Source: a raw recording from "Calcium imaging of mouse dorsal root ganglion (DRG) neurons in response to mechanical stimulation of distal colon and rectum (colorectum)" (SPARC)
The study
The authors remove mouse colorectum with spinal nerves and dorsal root ganglia (DRGs, T12 to S1) attached, keep them in 32–34°C Krebs solution, and image ganglia while stimulating the colorectum mechanically, then chemically, to map responding afferents.

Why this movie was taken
It is one of many recordings across mice, spinal levels and stimuli, not chosen for its content. It shows the S1 ganglion of mouse 20200907 (saline group; sex not given). The file name indicates graded distension, steps from 15 to 60 mmHg; onset times are not recorded. VGLUT2 sensory neurons express GCaMP6f (brighter when calcium rises). Only a small share of a ganglion's neurons serve the colon. Left: widefield fluorescence, reduced in size. Right: same field, aligned, showing each spot's rise over baseline relative to its surroundings (black none, white 7%), lightly smoothed in space and time; it hides field-wide changes, and focus shifts, movement or debris can light it up. Rings or crescents there when tissue shifts are probably dust. The 175 frames are one in 7 of 1225, so brief events can be missed. No time stamps (complete recordings in this series last about 30–35 s); scale not recorded.

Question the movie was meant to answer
Do any neurons in this ganglion change calcium during colorectal distension, and if so, where and when?

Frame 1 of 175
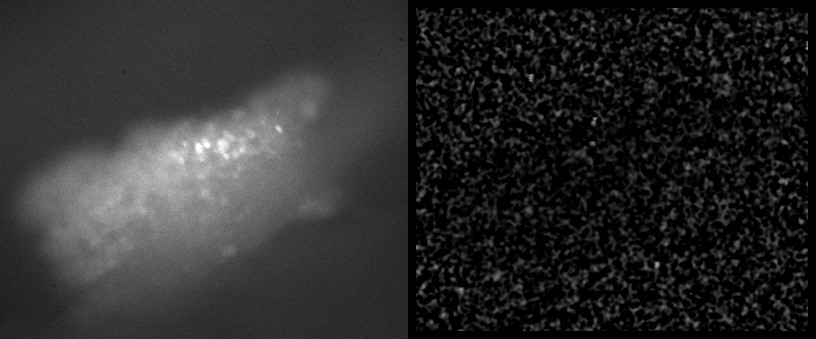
This is a mouse S1 dorsal root ganglion, a cluster of sensory cell bodies still wired to the colorectum. Each neuron is pseudounipolar, with one axon branch running to a peripheral target and the other toward the spinal cord. At sacral levels, colorectal afferents are known to travel mainly in the pelvic nerve. When distension stretches the gut wall, mechanically gated channels depolarise their endings. Spikes that reach the soma open voltage-gated calcium channels, and GCaMP6f in the VGLUT2 neurons brightens, then fades as calcium is cleared. Steps from 15 to 60 mmHg should separate low-threshold from high-threshold afferents, but only a few somata here are likely to serve the colon.

For now the ganglion shows no detectable response. A group of small, bright somata lies near one long margin, while most others blur into a hazy glow, probably because they sit deeper or out of focus. Steady brightness does not mean firing: those cells may express more sensor, lie nearer the surface, or hold high resting calcium, perhaps from dissection damage. The change map shows only fine speckle, equally present outside the tissue, so it is noise, and no soma stands out above baseline. Whether pressure has yet been applied cannot be told.

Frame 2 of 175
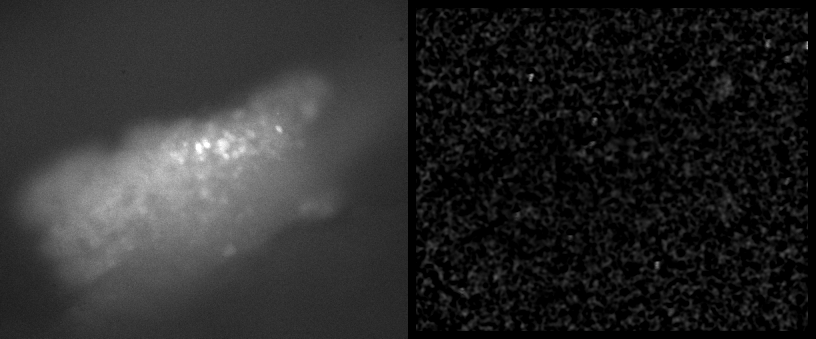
The ganglion is still at rest as far as GCaMP6f can show. If this recording has the usual length, about 0.2 s has passed, enough for GCaMP6f to begin brightening in a soma that received a strong burst of spikes. The bright somata near the margin keep the same pattern and brightness, and none stands out in the change map, so their glow still looks like steady sensor signal rather than new calcium entry.

Two faint, diffuse patches lie over one end of the ganglion, at its tip and at a small lobe on the opposite margin. They are broad, barely above the noise and follow tissue edges, so a slight shift of the tissue is more likely than neurons firing together, though only later frames can settle it. The few pinpoint spots that persist are smaller than somata, and at least one lies off the tissue, so they are probably camera or dust artefacts.

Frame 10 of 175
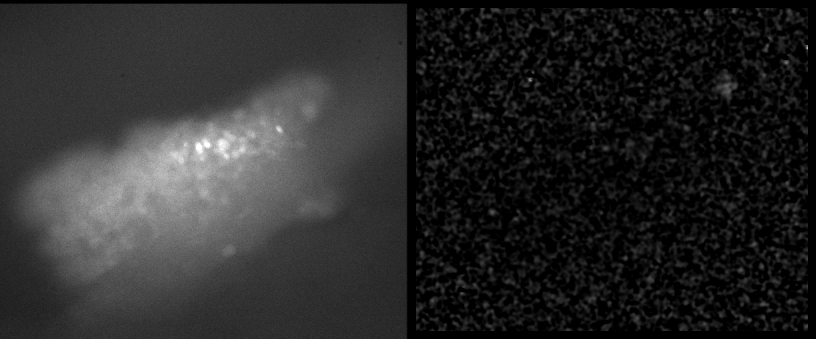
The ganglion is pulled sideways late in this interval and stays there, the first sign that something may be acting on the attached gut or nerves. It holds still for the first seven frames, then moves over about two frames and does not spring back. Filling of the colorectum could pull on the nerves like this, but one shift alone cannot separate that from a disturbance of the bath.

No neuron clearly answers it. The faint patch at the tip has lasted about 1.5 s, if the recording has the usual length, and looks slightly brighter and more compact after the shift, while the patch at the opposite lobe has sunk back into the noise. A blurred, roughly soma-sized rise would fit slow calcium build-up in a neuron below the focal plane. However, the patch was there before the shift, its raw fluorescence changes by less than the noise, and the tissue edge there may simply lie at a different focus. The bright somata near the margin stay unchanged. The pinpoints weaken around the movement, supporting dust or camera artefact.

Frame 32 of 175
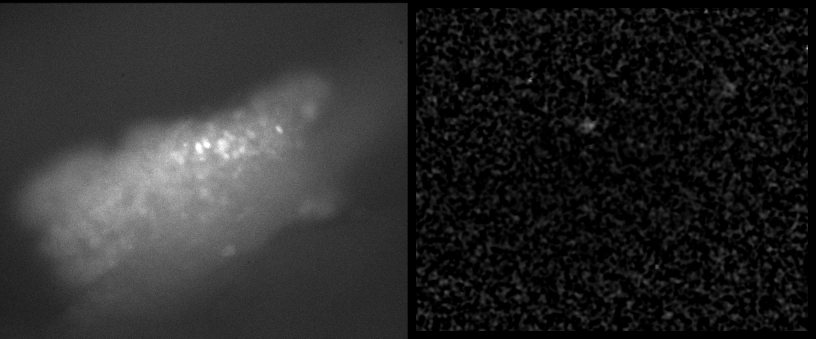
One cell at the ganglion's long margin, just outside the group of bright somata, probably has a brief calcium rise. A compact, roughly soma-sized signal appears about 0.4 s ago, if the recording has the usual length, and its raw fluorescence climbs about 3% over its surroundings, between four and five times the frame-to-frame noise. It begins while the ganglion is still held in its displaced position; the tissue starts to slide back only in the latest frame, so that movement did not start it. A burst of spikes opening calcium channels in one soma would rise this fast, and a single responder is plausible where few neurons serve the colon. The cell lies on a dim tissue edge with a dust-like pinpoint beside it, so the reading is moderate rather than firm.

A fainter, soma-sized rise of about 2% also came and went near the margin at the end far from the tip, about 2 s ago, and is too weak to judge alone. The tip patch held throughout the displacement, roughly 4 s, without growing, and begins to dim as the tissue moves, which fits focus or position better than slow firing. The bright somata remain steady, so there is no sign of a group response.

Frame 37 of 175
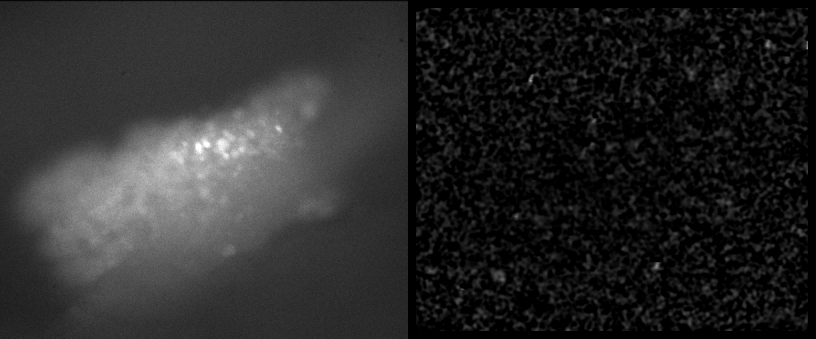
The ganglion slides back most of the way toward its starting position, and no neuron gives a sustained signal meanwhile. The margin cell's rise fades and breaks up within about half a second, if the recording has the usual length. Calcium clearance after a short burst could be this quick, but the fade runs alongside the slide and a change among the dust-like pinpoints, so how fast the cell itself recovered cannot be read. Its rise is not undermined, because it began before the tissue moved.

The tip patch fades with the same slide and takes a loose, ring-like outline at times, which fits displacement or focus change better than calcium filling a soma.

A new weak, roughly soma-sized patch has appeared near the margin at the opposite end of the ganglion in the latest frames, after the slide is largely over. It has no clear counterpart in the raw fluorescence yet, so whether it is calcium entry depends on whether it grows and persists. The bright somata stay steady.

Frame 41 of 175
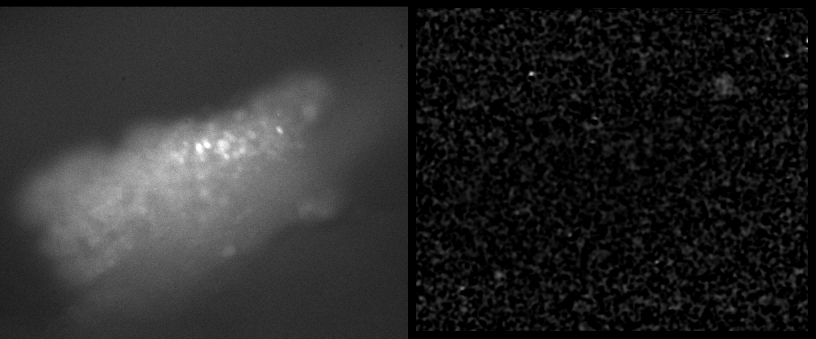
One cell near the margin at the far end from the tip probably had a brief calcium rise. The patch that was new in the last note kept its place and roughly soma-like shape, and its raw fluorescence rose about 3% over its surroundings, four to five times the noise, before fading. It lasts about 1 s in all if the recording has the usual length, as a short burst of spikes followed by calcium clearance would. The cell peaked while the tissue lay near its resting position, before the preparation moved. Only its fading overlaps that movement.

The ganglion then shifts in the last two frames, in the same direction as the first shift and further. A second, stronger pull from the gut would do this, though a single repeat does not prove it. The tip patch brightens again with the shift, so displacement or focus change explains it better than renewed firing. The bright somata stay steady, so the movement brings no group response. The far-end cell fired between the two displacements, which gives no reason to link it to distension.

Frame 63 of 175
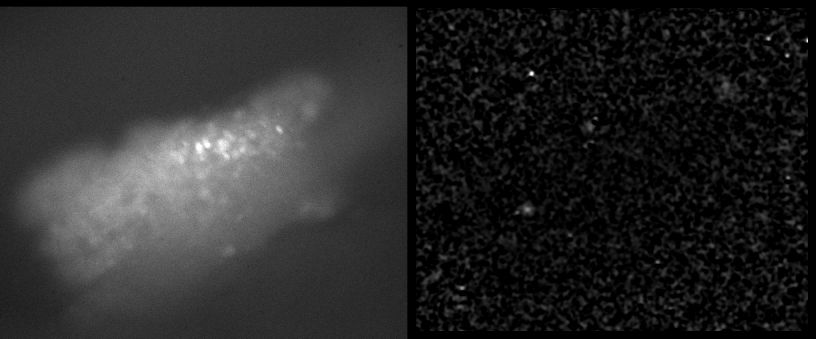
Two neurons probably have brief, repeated calcium rises while the ganglion is held in its second displaced position. A compact, roughly soma-sized signal at the long margin, just outside the bright somata, rises weakly to about 2% and is gone within about 1 s (if the recording has the usual length), then returns faintly near the end. It is the same place as the earlier margin rise, so one cell firing intermittently is likely.

A second, clearer one appears inside the ganglion body, toward the far end from the tip, after the first has faded. Its raw fluorescence climbs about 4% over its surroundings within roughly 0.6 s, about nine times the noise. It falls to about 1%, jumps to a second peak one frame ago and is now dimming again. It lies away from any tissue edge and keeps its place, as a soma firing two bursts would, with calcium only partly cleared between them. The tissue does not shift during either burst, and the two cells fire at different times, so movement is a poor explanation. Pinpoint artefacts beside both cells blur their outlines but not their timing.

The tip patch stays broad and wavering, the far-end patch has not returned, and the bright somata are steady. The held displacement may mark distension, but the body cell begins about 2 s after it starts, so spontaneous firing is as possible.

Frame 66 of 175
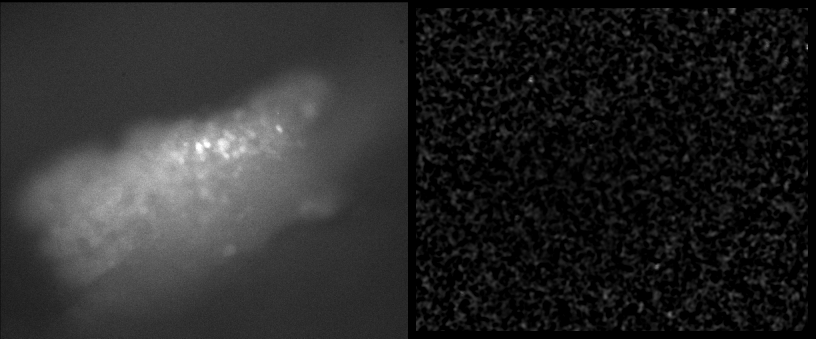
The body neuron finishes its second burst and clears its calcium, returning to baseline within about 0.5 s, if the recording has the usual length. Its signal dims stepwise in place, without breaking up, and was already falling for about two frames before the tissue moved. That order fits a soma whose spikes have stopped, with calcium pumped out and into internal stores, and keeps it a probable neuron. The last part of the fall overlaps the movement, so the speed of clearance is uncertain.

The ganglion slides back toward its resting position during this interval, ending a displacement held for about 4–5 s. The margin cell's faint signal, the tip patch and the dust-like pinpoints all fade with that slide. For the tip this points to displacement or refocusing; for the margin cell, release of a stretch and loss of focus cannot be told apart. The bright somata stay steady, so no group response to distension is evident.

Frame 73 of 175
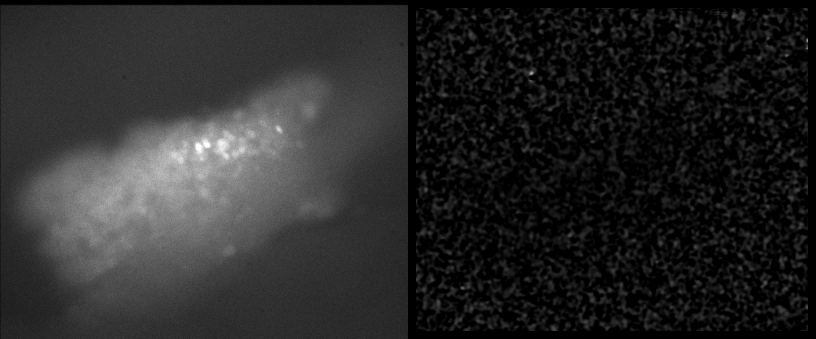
The ganglion stays quiet for about another 1.3 s, if the recording has the usual length. Neither candidate neuron brightens again, and the bright somata hold their level. Sustained firing would keep calcium entering faster than a soma can clear it and hold GCaMP6f up, so no visible cell seems to be responding that way. Distension may not be under way, the colon afferents here may lie too deep, or their spikes may be too sparse to show in the soma.

The tissue shifts again at the very end, and the pinpoint beyond the ganglion's edge jumps at that moment, which confirms that it is not a cell. The body candidate does not reappear with this shift, so movement alone does not always produce it. That keeps a brief burst there possible, though a different direction or focus change could still explain it. At most, the tip shows a trace barely above noise, again coinciding with movement.

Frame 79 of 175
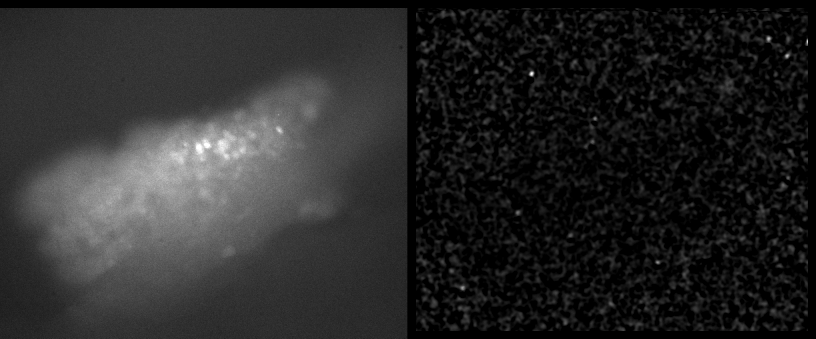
The ganglion is pulled into a held, displaced position for a third time, and its neurons still give no clear response. The pull is in the same direction as the two before, reaches further, and starts about 33 frames after the second, the same gap as between the first and second (about 6 s if the recording has the usual length). A regular series of growing, held pulls is what stepped filling of the colorectum should do to ganglia tethered by its nerves, so these probably mark the distension steps; the pressure itself is not recorded.

Near the margin cell, a faint patch shows for about two frames and sinks into the noise, so any calcium rise there would be slight and brief. The tip patch returns as the tissue shifts, is most compact mid-interval and is fading now. The dust-like pinpoints, some well outside the ganglion, brighten with the shift and stay up, which supports displacement or refocusing for the tip. A small spot inside the ganglion body also sharpens late, but it is narrower than a soma and matches the pinpoints, so it does not revive the body cell. The bright somata stay steady, so nothing points to sustained calcium entry in the visible cells at this presumed step.

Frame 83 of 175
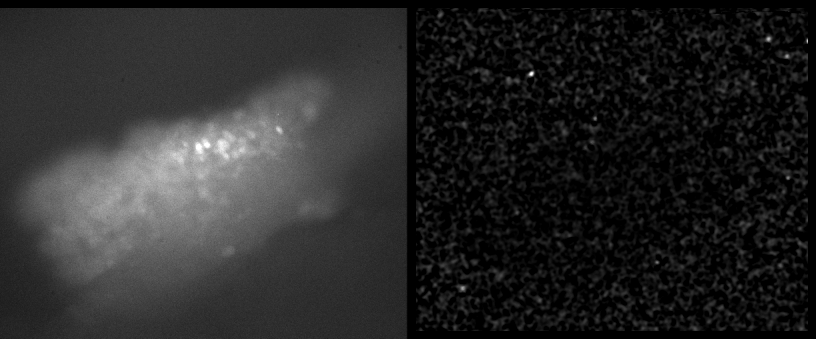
The ganglion's visible neurons stay quiet for roughly another 0.7 s, if the recording has the usual length. The bright somata near the margin hold their level, and neither the margin candidate nor the body candidate rises again. The tip patch keeps fading and is now hard to tell from noise. Slow calcium clearance could look like this, but its earlier link with tissue shifts still favours refocusing.

The small spot inside the ganglion body also sinks almost to noise. A brief burst followed by clearance would fade too, but this spot was narrower than a soma and a similar pinpoint elsewhere dims with it, so it probably was not a neuron. A faint smear that appears late beside the brightest pinpoint lies beyond the ganglion's edge, where there are no somata, so it is probably drifting debris or slight movement. Nothing here shows calcium entry driven by distension, although weak firing or deep cells could escape detection.

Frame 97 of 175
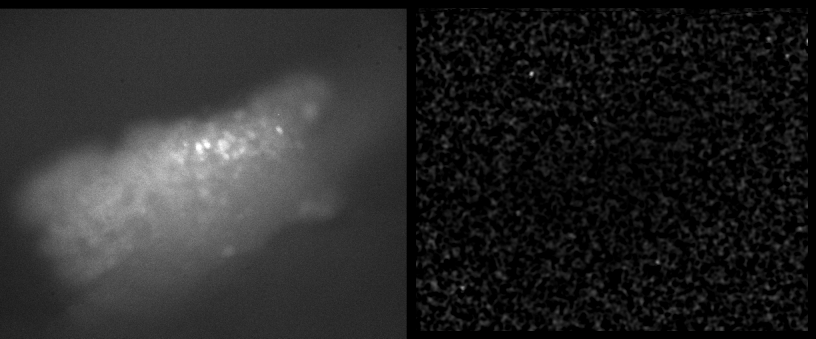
The neuron near the ganglion's margin, at the end far from the tip, probably fires another brief burst early in this interval. A compact, roughly soma-sized rise appears there and is gone within about 0.9 s at most, if the recording has the usual length. Its raw fluorescence gains about 2%, only about three times the noise. It lies where the earlier far-end patch lay, and the tissue stays steadily displaced while it comes and goes, so a shift does not explain it. A short calcium influx followed by clearance is plausible; passing debris is less likely to return to the same place.

The cell fires in the middle of the third held displacement, but its earlier and stronger burst came between displacements, so its timing does not follow the presumed distension steps.

The rest of the ganglion stays quiet for about 2 s more. The bright somata hold their level, and the tip shows only a passing trace. The pinpoints begin to weaken together at the end. So brief a rise in one cell does not show a sustained distension response; spontaneous firing is at least equally possible.

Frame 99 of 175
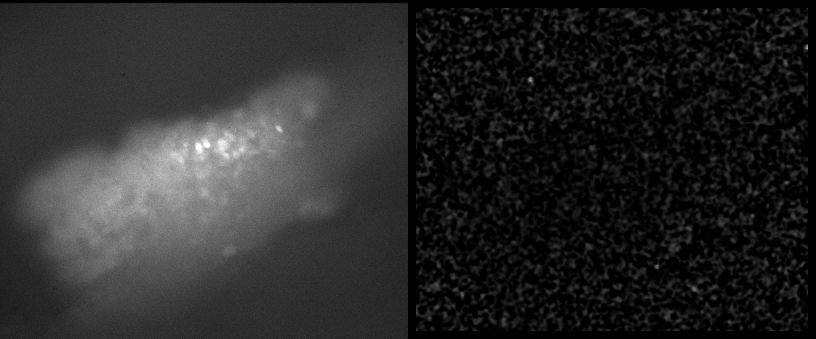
The ganglion is released from its third held displacement early in this interval, and no neuron responds to the release over about 0.4 s, if the recording has the usual length. The tissue slides most of the way back within about two frames. If these pulls mark distension, the gut has probably just emptied, although the pressure is not recorded. The bright somata hold their level, and the margin, body and far-end sites all stay within the noise. A neuron that had just fired a strong burst should still be visible, because GCaMP6f takes a few tenths of a second or more to fade, so probably no near-surface soma did so here. Sparse spikes or deep cells could still be missed.

The pinpoint beyond the ganglion's edge breaks up as the tissue slides and partly recovers, as dust would, while a faint speck appearing late also lies off the tissue. The tip dims slightly as the tissue returns, the opposite of what it does when displaced, which again marks it as a focus or position effect. None of the candidate neurons lights up with this shift, so movement alone does not produce their signals.

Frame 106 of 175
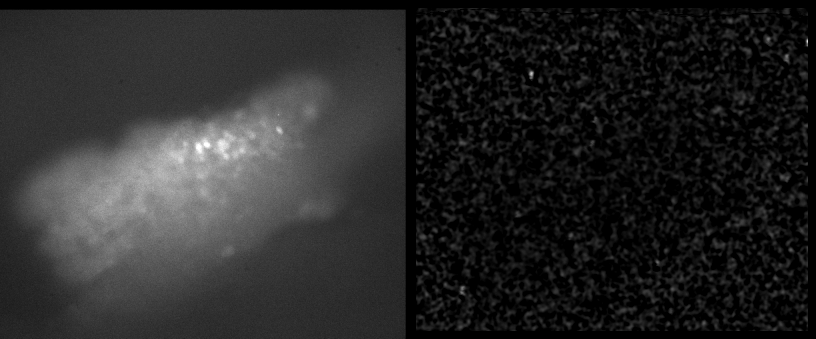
The ganglion rests, then is pulled into its fourth and largest displacement in the last frame. The onset comes about 32 frames after the third, matching the earlier spacing (about 6 s if the recording has the usual length), and the tissue goes further than in any earlier pull. Vibration or bath flow would not produce four evenly spaced, held and growing pulls. Stepped distension would, so this probably marks the start of the fourth step, expected to be the strongest (60 mmHg). Related work on this preparation used four computer-controlled steps of 5 s each (PMC6513768), though this recording carries no pressure trace.

Until then the visible neurons stay quiet for about 1.2 s. The bright somata hold their level, and the margin, body and far-end sites stay within the noise, as expected if the gut was empty. Pinpoints beyond the ganglion strengthen with the pull, as dust would. No candidate site lights up in that first frame, but one frame is too short for a strong calcium rise to develop, so the response to this step is not yet known.

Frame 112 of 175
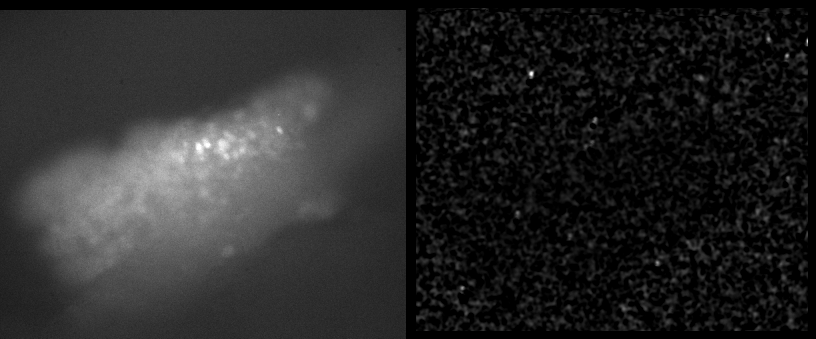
The body neuron may have a small calcium rise just after the largest pull begins, but movement keeps this uncertain. A faint, two-part patch appears inside the ganglion body, toward the far end from the tip, about one frame after the preparation shifts. One part lies where the body neuron fired earlier, and its raw fluorescence gains about 2%, some five times the noise but roughly half its earlier rise. The other part is a pinpoint that stays narrow, like the off-tissue dust. The patch is clearest for about two or three frames, then shrinks to that pinpoint, within about 1 s if the recording has the usual length. A short burst at the onset of distension would fit the soma-like part.

However, a beaded streak beside the bright somata strengthens and fades at nearly the same time, while the pinpoint beyond the ganglion brightens and stays up. Shared timing points to displaced tissue texture or dust for at least some of this. The earlier releases and the third pull did not light this site, so movement does not always do so. The bright somata hold their level, so sustained, distension-driven firing remains undetected in the visible cells.

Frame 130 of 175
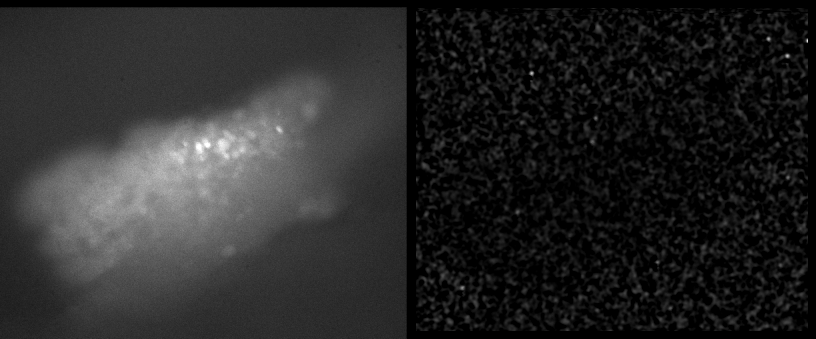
The ganglion's visible neurons stay quiet through the rest of the largest displacement, about another 3.3 s if the recording has the usual length. If that pull is the top distension step, high-threshold afferents should be firing now, yet the bright somata hold their level and no rounded, soma-sized rise builds up at the tip, margin, body or far-end sites. The body site keeps only a weak, wavering trace of about 1%, which fades without a second peak. A neuron driven steadily by a held pressure should accumulate calcium over this time, so the quiet argues against sustained firing in the cells in focus. Sparse spikes, rapidly adapting bursts or deep somata remain possible.

The tissue starts to slide back in the last frame, after a hold of about 4–5 s. The pinpoint left inside the ganglion body, which never widened, dims then with the pinpoints beyond the tissue. Calcium in one soma has no reason to follow off-tissue dust, so this supports dust as its source. The beaded streak beside the bright somata flickers weakly without filling a cell body. The faint haze beyond the small lobe wanders off the tissue, so it is probably background noise rather than afferent activity.

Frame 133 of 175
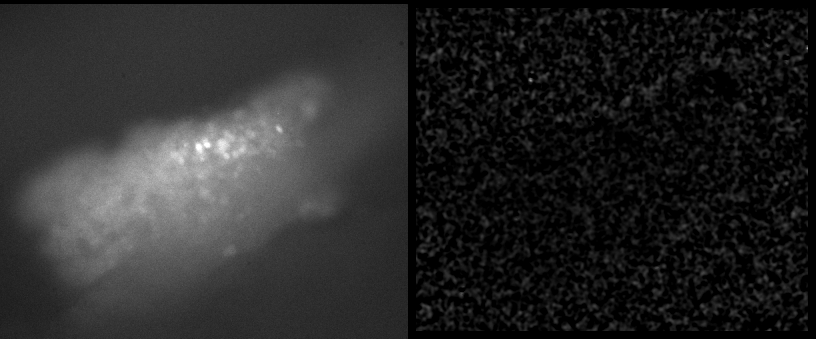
The ganglion's visible neurons still show no calcium rise over about another 0.5 s, if the recording has the usual length. The bright somata hold their level, and the margin, body and far-end candidate sites show no compact, soma-sized signal.

The tip now does the opposite of its earlier patch. A region there, broader than one soma, loses even the usual speckle of the change map and widens stepwise, so its fluorescence has probably dipped below its surroundings. Neurons clearing resting calcium together could dim it, but the preparation shifts over the same frames, the dust-like pinpoints fade, and a weak haze appears along the long margin's edge. Tissue tilting or leaving focus explains all of these better. Since the tip can swing both ways as the tissue moves, its earlier brightening is still less likely to have been a firing neuron. Movement could also hide a weak burst here, so this quiet does not exclude a response to distension.

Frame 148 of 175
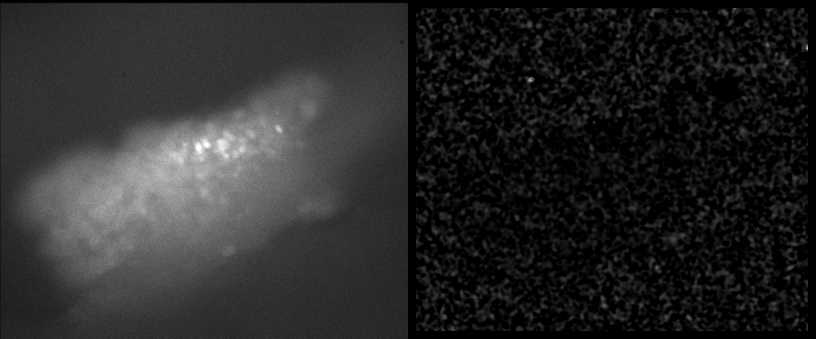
The ganglion's visible neurons stay quiet for about another 2.8 s, if the recording has the usual length. The bright somata hold their level and no rounded signal builds at the margin, body or far-end sites, so near-surface cells still give no sign of the calcium build-up that sustained firing should produce.

The dip at the tip persists but does not keep widening; it narrows early to a more compact patch and then wavers. Lower resting calcium or bleaching in one bright soma could hold a spot down like this. However, a faint, unsteady band of rise sits just outside it along the tissue edge, and such a paired loss and gain fits a tip that has settled slightly displaced or out of focus.

A weak patch seen now at the lower margin, near the small lobe, lies at or just beyond the tissue edge, close to an off-tissue pinpoint. It is probably debris or edge movement, unless it persists with a soma-like shape.

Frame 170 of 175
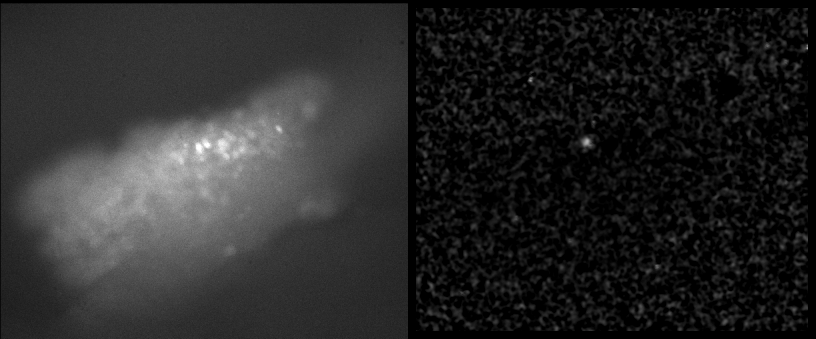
One neuron is now probably taking up calcium, the strongest candidate so far. A compact, rounded, soma-sized rise appears just inside the long margin, beside the bright somata on the side away from the tip. It was absent about 1.3 s ago, faint about 0.7 s ago and is now clearly brighter in the same place, if the recording has the usual length. Its raw fluorescence has gained 3–4% over its surroundings, about eight times the noise. This growth fits a soma receiving repeated spikes, with calcium entering through voltage-gated channels faster than it is cleared. The off-tissue pinpoint stays nearly steady and the tissue does not shift, so movement does not explain it.

The other bright somata hold steady, so this is no field-wide response. The patch near the small lobe did not persist, supporting debris or edge movement. The cell starts about 6–7 s after the tissue slid back from its last and largest displacement. If those pulls mark the distension steps, this neuron is firing with the gut no longer stretched, so spontaneous firing or a delayed effect is more likely than a direct response to pressure.

